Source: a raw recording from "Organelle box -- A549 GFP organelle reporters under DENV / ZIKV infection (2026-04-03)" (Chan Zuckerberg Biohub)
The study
Live A549 human lung adenocarcinoma cells, each well carrying one GFP-tagged organelle marker, were imaged in 3D every 6 hours on a spinning-disk confocal. Wells were infected with dengue or Zika virus or left uninfected.

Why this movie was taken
It is one field of many in a collection made to follow organelles over time with and without infection; nobody chose it for what it shows. It comes from the Zika-virus well, D3 (9 fields with this marker, which may overlap). Left panel: GFP-tagged PNPLA2, a lipid droplet marker, as a maximum projection that may not span the cells' whole depth, shown at gamma 0.7 with fixed contrast; the brightest parts can saturate. Right panel: label-free phase of the same field, one plane. Scale 0.352 µm per pixel. There are only 4 frames, at 0, 6, 12 and 18 h after the first; filming began a few hours after virus was added, at an unstated dose. No channel shows which cells are infected. Cells can move, divide or detach unseen between frames, and bleaching, drift and focus were not corrected. Dengue and uninfected movies exist for comparison.

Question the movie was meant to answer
Do the distribution and brightness of the PNPLA2 signal, and the cells' shape and number, change over 18 h in a Zika-exposed well, and if so, how?

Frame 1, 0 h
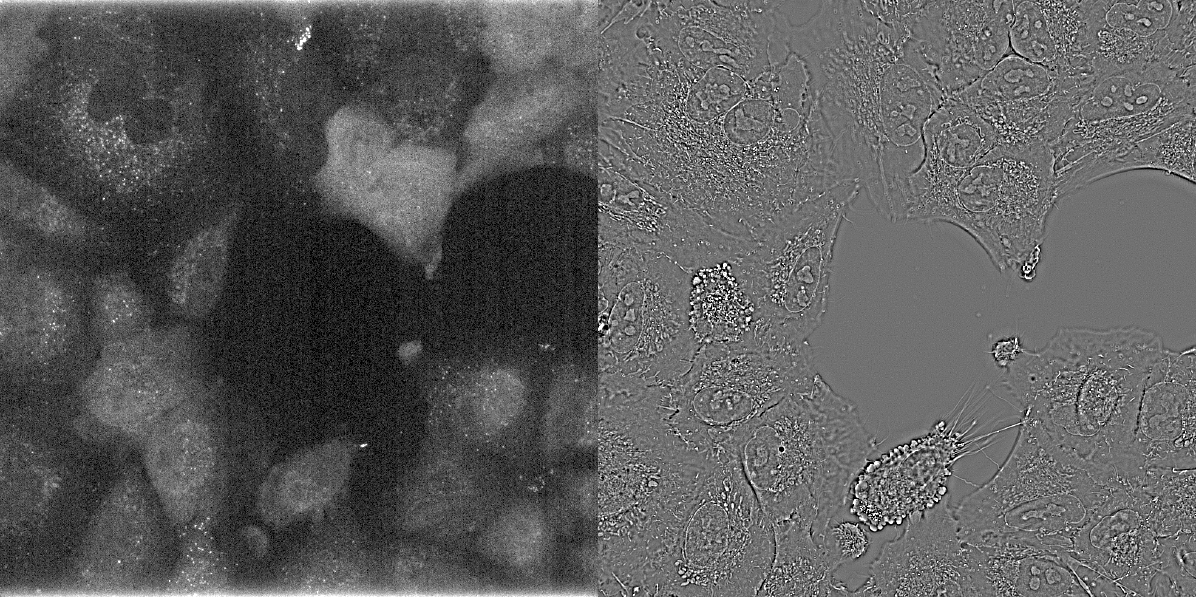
These are A549 lung epithelial cells, which spread into a flat sheet and store neutral fat in lipid droplets. PNPLA2 (ATGL) is the lipase that starts triglyceride breakdown at the droplet surface, releasing fatty acids for mitochondria and membrane synthesis. Its GFP signal therefore reports where the lipase sits, with bright puncta probably marking lipase on droplets and haze an unbound or unresolved pool; it does not measure fat content or enzyme activity. In other work, flaviviruses remodel ER membranes, their capsid protein binds droplets, and dengue promotes droplet consumption, so Zika could plausibly shift this balance.

A few hours after virus addition, most cells are well spread with clear nuclei and nucleoli, bordering a large cell-free gap. Lipase distribution already differs between cells: a broad cell area at upper left, containing two adjacent nuclei, has many puncta beside dark nuclei, whereas cells at the gap's upper edge are bright but mostly diffuse, with few puncta. Two compact, heavily blebbed cells, one trailing retraction fibres, appear to be losing adhesion and are probably stressed or dying; small GFP-positive bodies nearby may be cell fragments. At this early stage, neither these cells nor the lipase differences can be attributed to Zika.

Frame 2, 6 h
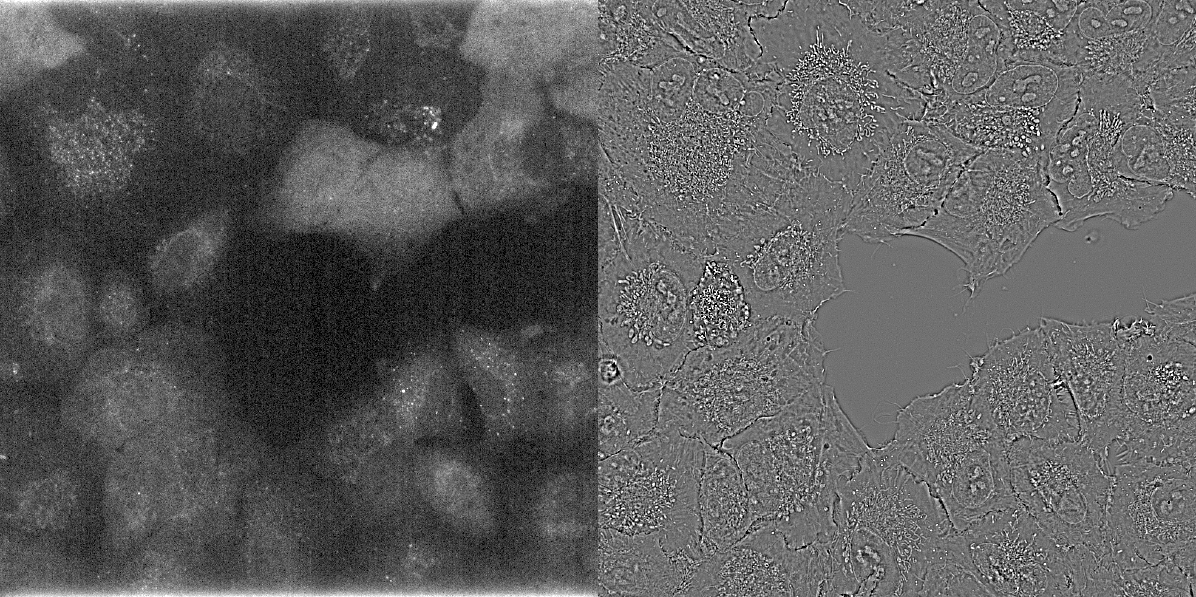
The sheet is closing its gap: bare substrate falls from about 16% to 10% of the field as cells spread in from both sides, most clearly along the right part of the upper edge and along the lower edge to the right of where the fibre-trailing cell sat. This is ordinary epithelial spreading, probably driven by lamellipodia, and shows that many cells remain adherent and motile. That blebbed cell is no longer recognisable; it may have detached or re-spread unseen. The other still sits compact in place, so my suggestion that it was losing adhesion is weakened.

PNPLA2 remains cell-specific. The bright upper-edge cells are still almost wholly diffuse, while two lower-edge cells carry distinct puncta. The brightest puncta now sit in a spread cell just behind the upper edge, over a cluster of coarse phase granules, so lipase can concentrate without cell collapse. In the broad upper-left area, puncta gather into a compact patch beside the nuclei without becoming brighter, again matching phase granules. Several other cells show coarser perinuclear granules, perhaps from organelle clustering, though focus could contribute. Early infection could reorganise droplets this way, but so could changing cell shape; nothing here separates them.

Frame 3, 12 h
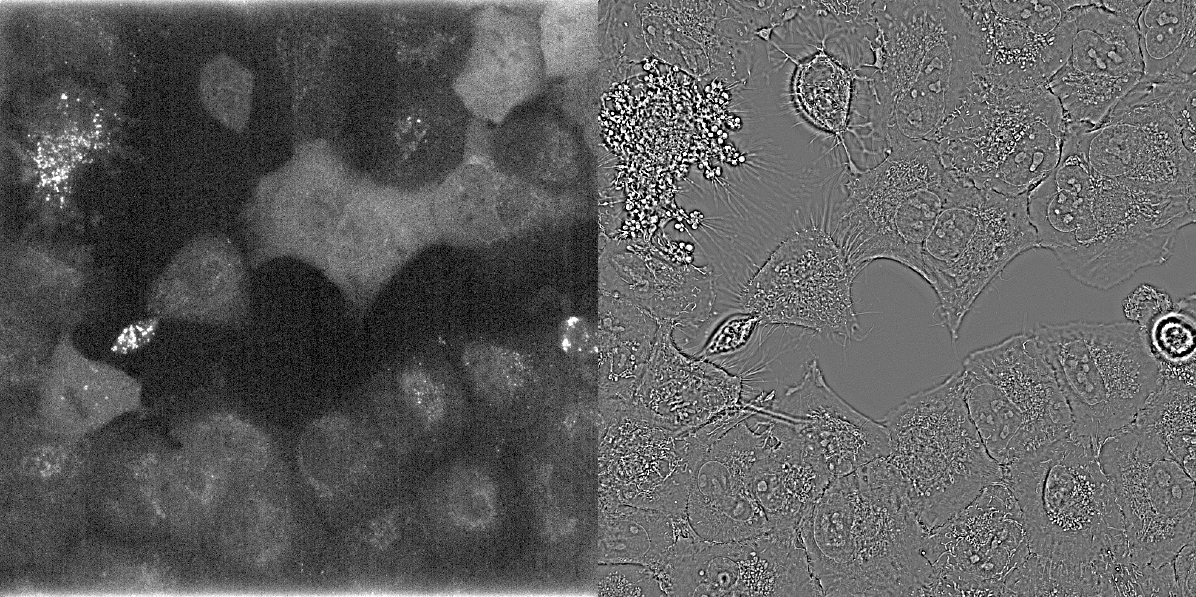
Several cells have now lost their spread shape and some are probably dying, so new free space opens on the left even as the upper-right edge keeps advancing into the original gap. The broad upper-left area with two nuclei has apparently collapsed into a heavily blebbed mass, with fine processes, probably retraction fibres, on the bared substrate; this suggests actomyosin contraction and apoptosis-like death. A cell near the top has also contracted but lacks such blebbing, so early mitosis or reversible retraction remain possible.

PNPLA2 puncta are far brighter in the collapsed mass, a spindle-shaped cell and a rounded cell at right. The spindle is probably the earlier compact cell, which would revive the adhesion-loss suggestion I weakened at 6 h. Compaction stacks droplets in the projection, but lipase recruitment, droplet build-up or autofluorescence could contribute. Bright upper-edge cells remain spread and diffuse. Zika could drive this death, but nothing here identifies infected cells.

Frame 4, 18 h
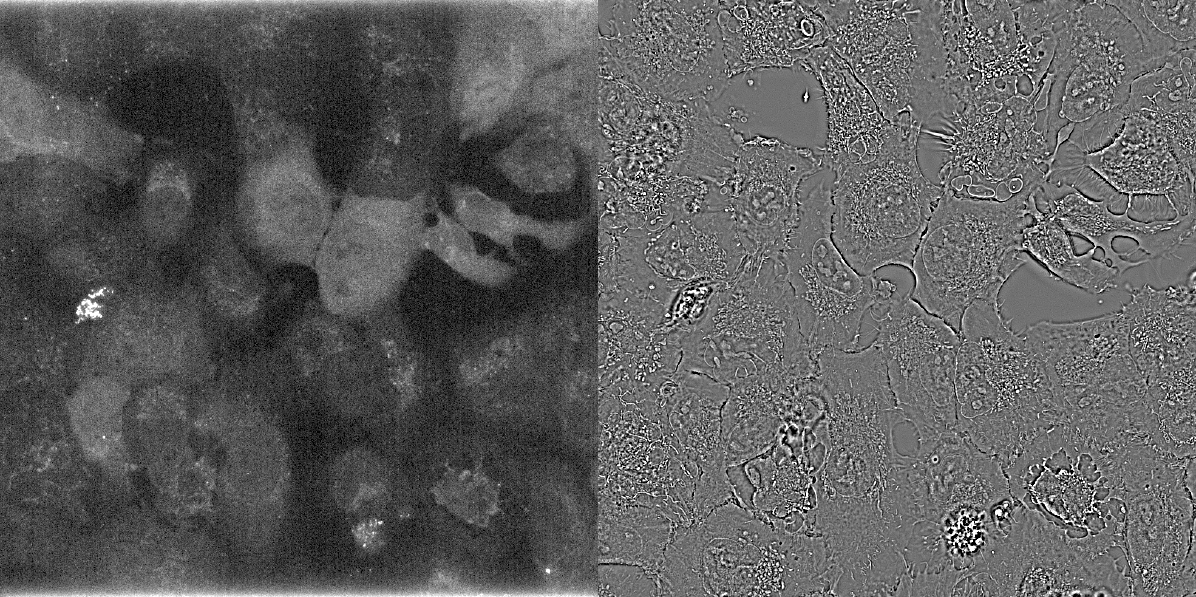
The sheet has almost healed: cells have spread across most of the original gap and of the space bared at 12 h, leaving roughly 5% of the field bare. The collapsed upper-left mass has lost its blebbed outline and bright PNPLA2 puncta, and spread cells with mostly diffuse lipase occupy the site. Coarse, blurred granular material lies over them and may be its remains. The dying cell area probably broke up or detached as neighbours moved in, although unseen re-spreading is possible.

Contraction is now appearing elsewhere. A cell at the right has pulled back onto retraction fibres, the adjoining diffuse-bright edge cells have narrowed with openings between their lobes, and three lower cells are ragged or compact. Only the compact, blebbed one carries bright puncta, while the spindle keeps its own. Shape change alone therefore does not concentrate the lipase; recruitment to droplets, droplet build-up or autofluorescence in particular stressed cells could.

Most spread cells show diffuse or weakly punctate lipase, so there is no sheet-wide switch. Scattered cell loss alongside continued migration fits asynchronous Zika damage, but also ordinary culture turnover or imaging stress; this field alone cannot decide.

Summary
PNPLA2 starts triglyceride breakdown at lipid droplets. Its GFP signal shows where the lipase sits: puncta are probably droplet-bound lipase, and haze is an unbound or unresolved pool. At 0 h, A549 cells bordered a wide gap. Most were spread, two were compact and blebbed, and the lipase was punctate in some cells but diffuse in others. By 6 h, cells were spreading into the gap; puncta gathered beside the nuclei in one broad upper-left area, and a spread cell behind the upper edge gained a bright cluster. By 12 h, the upper-left area had apparently collapsed into a blebbed mass with very bright puncta, baring substrate, while a spindle-shaped cell and a rounded cell were also brightly punctate. By 18 h, the mass's outline and puncta were gone, possibly leaving granular remains, neighbours had covered most openings, and other cells were contracted or ragged. Local damage, probably including death, thus coexisted with migration that kept repairing the sheet. Whether Zika caused that damage is unknown.

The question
Partly. The PNPLA2 signal changes in individual cells, without a shared shift across the sheet. Bright puncta appear in one spread cell at 6 h, fading there by 18 h; in the collapsed mass, spindle and rounded cell at 12 h; then in the spindle and a compact lower cell at 18 h. Most spread cells stay diffuse or weakly punctate. Cell shape clearly changes: spreading dominates from 0 to 6 h, and contraction appears in new cells at 12 and 18 h. Bare substrate goes from about 16% to 10%, back to about 15%, then to about 5%. Cell number remains unresolved because division, detachment and entry could go unseen. Three uninfected fields from two wells also closed their gaps and held some retracted cells, but showed no comparable large blebbed masses with very bright puncta at 12 or 18 h. Two other fields of the Zika well held refractile, disrupted cells, some with bright puncta. That favours extra damage in the Zika well, but it is one well with no infection marker, so infection is not shown to be the cause. In other work, wild-type A549 cells given a low Zika dose kept their confluency for six days (PMC7349056), so such early death would not be expected of every infected cell.

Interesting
1. Compaction alone may not brighten puncta. The blebbed cells at 0 h were compact but only diffuse or weakly punctate, and the one still present at 6 h, probably the bright spindle at 12 h, remained so. If it is the same cell, its puncta signal rose more than tenfold while total projected signal rose far less, about 1.2- to 2.4-fold depending on background, with the brightest puncta saturated. A contracted cell at 12 h had no bright puncta, and a spread cell at 6 h did. This weakens stacking and favours lipase recruitment from the haze, with droplet accumulation or autofluorescence still possible. Confidence: moderate. Test with neutral-lipid dye, untagged cells and integrated z-stack intensity.

2. Bright upper-edge cells stay diffuse through 12 h, and two adjacent bright cells there at 18 h, probably the same pair, are diffuse too, suggesting a lasting cell state. High expression, few droplets or regulators limiting lipase binding could explain it. Similar bright diffuse cells occur in uninfected fields, so the state does not require infection. Confidence: high for persistence to 12 h, low for cause. Test by oleate loading, lipid dye and staining for CGI-58 and G0S2.

3. Phase granules gather around several nuclei at 6 h, with matching PNPLA2 puncta in some cells but not others, and look less clustered at 12 h. Other organelles, or droplets lacking lipase, may be repositioning. Perinuclear granules are also common in uninfected cells, so Zika need not be involved. Confidence: low, given focus changes. Test with organelle dyes, Zika NS3 staining and denser time-lapse.

